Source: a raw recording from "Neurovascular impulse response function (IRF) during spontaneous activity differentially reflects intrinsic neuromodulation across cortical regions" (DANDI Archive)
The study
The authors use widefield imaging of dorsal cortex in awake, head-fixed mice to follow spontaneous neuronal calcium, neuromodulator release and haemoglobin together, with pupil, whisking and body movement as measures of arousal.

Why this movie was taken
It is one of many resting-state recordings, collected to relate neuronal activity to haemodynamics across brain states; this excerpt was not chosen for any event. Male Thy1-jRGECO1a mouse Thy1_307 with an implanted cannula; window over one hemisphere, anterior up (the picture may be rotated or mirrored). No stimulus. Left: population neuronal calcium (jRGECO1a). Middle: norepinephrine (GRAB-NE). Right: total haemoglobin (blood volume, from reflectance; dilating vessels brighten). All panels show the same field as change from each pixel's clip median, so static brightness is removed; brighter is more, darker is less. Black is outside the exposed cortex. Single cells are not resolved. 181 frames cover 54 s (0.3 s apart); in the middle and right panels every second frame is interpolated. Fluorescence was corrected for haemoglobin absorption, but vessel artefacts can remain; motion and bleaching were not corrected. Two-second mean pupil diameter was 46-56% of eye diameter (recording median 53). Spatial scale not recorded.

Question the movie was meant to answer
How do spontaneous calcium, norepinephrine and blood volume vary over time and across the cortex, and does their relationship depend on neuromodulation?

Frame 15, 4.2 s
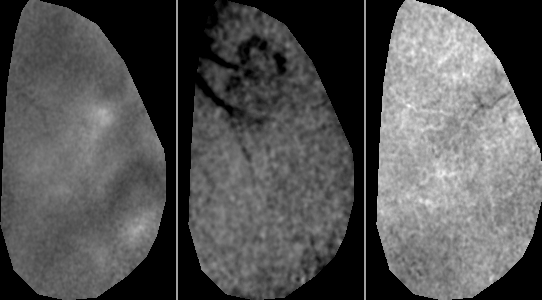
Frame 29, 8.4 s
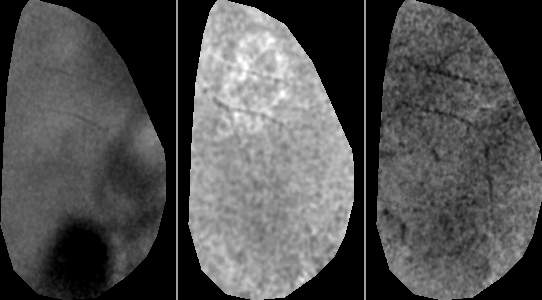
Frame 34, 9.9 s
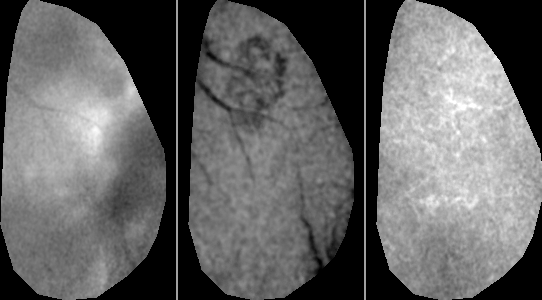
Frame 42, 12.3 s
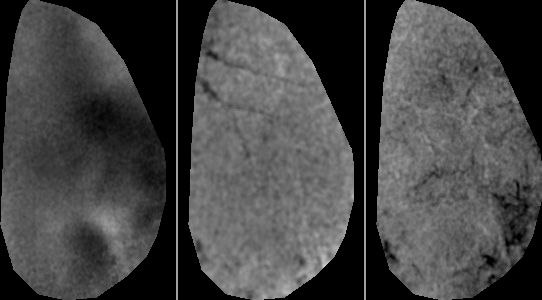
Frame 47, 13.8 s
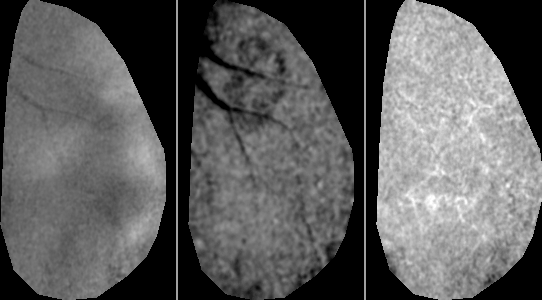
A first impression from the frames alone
One forked arteriole empties first, again and again, often while the rest of the network is full. Seen: the same short fork is sharply dark at 4.2-4.5, 10.8, 15.3-15.6, 18.3, 21.6, 33.9, 38.4, 46.2 and 52.2 s. At 4.5, 10.8 and 38.4 s central or posterior arterioles are still bright. The dark segment stops at about the same inner point each time, and the tissue around it often darkens next (15.6, 21.6, 52.2 s). The notes say GRAB-NE is low when several of these events begin. Inference: a proximal segment with its own contractile or pressure-sensitive behaviour may lead the cortex-wide constriction. A passive pressure change reaching a large feeder first, or a vessel that simply gives high contrast, could look the same. Conducted vasomotion is known, but a fixed leading segment repeating within 54 s is not explained by the background.

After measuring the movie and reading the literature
Artery fork darkens early, but not uniquely
In one 54-second recording from an awake mouse, a small artery fork lost its blood-volume signal before five other arteries in 10 of 12 falls and regained it before them in 10 of 12 rises, but about one in seven arbitrary patches of the same cortex did so as often, and the fork's striking inner branch was not found in two other recordings of that mouse.

The tests that matter most went against the proposed leading segment. Trunk and inner limb precede five other arterioles in 10 of 12 falls and 10 of 12 rises, but about one in seven displaced copies of the same regions precede them as often. The trunk is no earlier than its own tissue (7 of 12 falls, 8 of 12 rises), and the earliest pixels lie outside the fork. The fork refills early as well as emptying early, two falls have it late, and its lead vanishes in the usual 0.07-0.2 Hz band. Tests that would show an active wall, such as diameter, flow, breathing and conduction block, could not be run.

What is seen is still striking. In repeated frames a thin dark fork stands out while other arterioles are bright. The inner limb is the main part: it goes locally dark 13 times in 54 s, the trunk only once by the same threshold, and in 14 of 22 limb-dark samples other arterioles remain clearly full. No displaced copy among 3017 is as dark over nine listed events. Vein-edge motion accounts for 8% of its variance. The limb precedes its own tissue in 11 of 12 falls and 10 of 12 rises, and is largely independent of its sister limb (r=-0.14) though not truly opposed.

The processing cannot easily create the dark limb: median subtraction shifts level, not timing, and clipping is 3-5%. It does limit timing. Real haemoglobin samples are 0.6 s apart with interpolated frames between, so lags of 0.1-0.5 s are interpolated, and breathing may alias near 0.3 Hz. A 54 s excerpt also favours a chance run of about a dozen cycles.

In the same mouse the inner limb is unremarkable in 2 of 2 other recordings, with only moderate registration. The trunk's lead is mixed: 14/17 falls but 10/17 rises in one, 5/9 falls and 8/9 rises in the other, and a neighbouring lateral arteriole is similar. In other mice lateral cortex leads medial in 5 of 5 hemispheres, by only 0.03-0.06 s.

I therefore favour ordinary vasomotion with a weak regional gradient and one independent segment. Arterial-tree vasomotion with branch lags, and neighbouring arterioles oscillating independently in awake mice, are already in print. Local calcium explains about 11%; low GRAB may be haemoglobin contamination. The dataset record does not mention the fork; the paper was not available.

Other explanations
1. Fork-specific pacemaker leading cortex-wide constriction (about 3%). Needed: a lead unique to the fork, over its own tissue, stable across recordings. All came out against: 14-15% of displaced copies lead as often, trunk against own tissue 7/12 and 8/12, inner limb not distinctive in 0 of 2 other recordings. Remaining for: the limb itself precedes its own tissue in 11/12 falls and 10/12 rises in this clip only.
2. Local neuronal drive (about 20%, may coexist). Fork-minus-central calcium difference precedes the matching haemoglobin difference by 2.1 s, r=0.33, above the circular-shift 95% level of 0.26. Against: about 11% of variance; directly, local calcium against the fork peaks at lag 0 s with r=0.45, and central calcium against central haemoglobin is negative (-0.46 at 2.1 s), so the coupling is not orderly.
3. Low norepinephrine at onset. GRAB at nine listed times -0.38% against +0.03% overall (SD 0.78), circular-shift p=0.03. Of nine values six are negative and three positive. GRAB is anticorrelated with haemoglobin (r=-0.61), so residual absorption may explain it.
4. Passive pressure or aliased breathing (about 15%, may coexist). For: 0.3 Hz dominance, whole-field synchrony. Untestable here. Against: the two daughter limbs are largely independent (r=-0.14).
5. Motion, clipping, interpolation or noise producing the dark limb (about 4%). Against: 8% of variance from vein-edge motion, 3-5% clipping, 0 of 3017 copies as dark. These do not protect the sub-sample lag values.

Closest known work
Nearest opened: PMC12715225 (passages read). Anaesthetised rats, surface total haemoglobin, vasomotion driven by the arterial tree, either near-synchronous over middle cerebral artery branches or a slow travelling wave, proximal-distal lag about 0.95 s. Same: phase differences along and among surface arteries in total haemoglobin. Differs: rat, anaesthesia, about 0.1 Hz, no single recurrently dark limb.
PMC12361817 (passages read). Awake mouse laser speckle; arterial walls precede veins by about 0.33 s; its introduction states that vasomotion is patchy and neighbouring arterioles can oscillate independently or in opposite directions. Same: awake mouse, independence between neighbours. Differs: flow, 0.05-0.25 Hz.
Left as new: only one example of a limb dark 13 times in 54 s beside fuller arterioles, in one clip of one mouse.
Munting et al. 2023 on propagating vasomotion in awake mouse pial arterioles: seen only as a reference in PMC12715225; not opened (PMC10581236, opened as a guess, was an unrelated paper). PMC7481125 and PMC11023696: title and abstract opening only.

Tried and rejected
Fork as unique leader: rejected by displaced-copy null, own-tissue comparison and leading-pixel map. Constriction-only lead: rejected, rises lead too. True opposition of the daughter limbs: narrowed to independence. Inner-limb repeat in same-mouse movies: 0 of 2, even allowing +-3 px; registration correlations are only 0.54 and 0.69, so a missed thin limb is possible. Local-contrast cross-correlation for the limb: ambiguous, oscillating in sign. Motion: 8% of limb variance. Not possible here: native 10 Hz traces, full 10 min, diameter, breathing, blood pressure, conduction block.

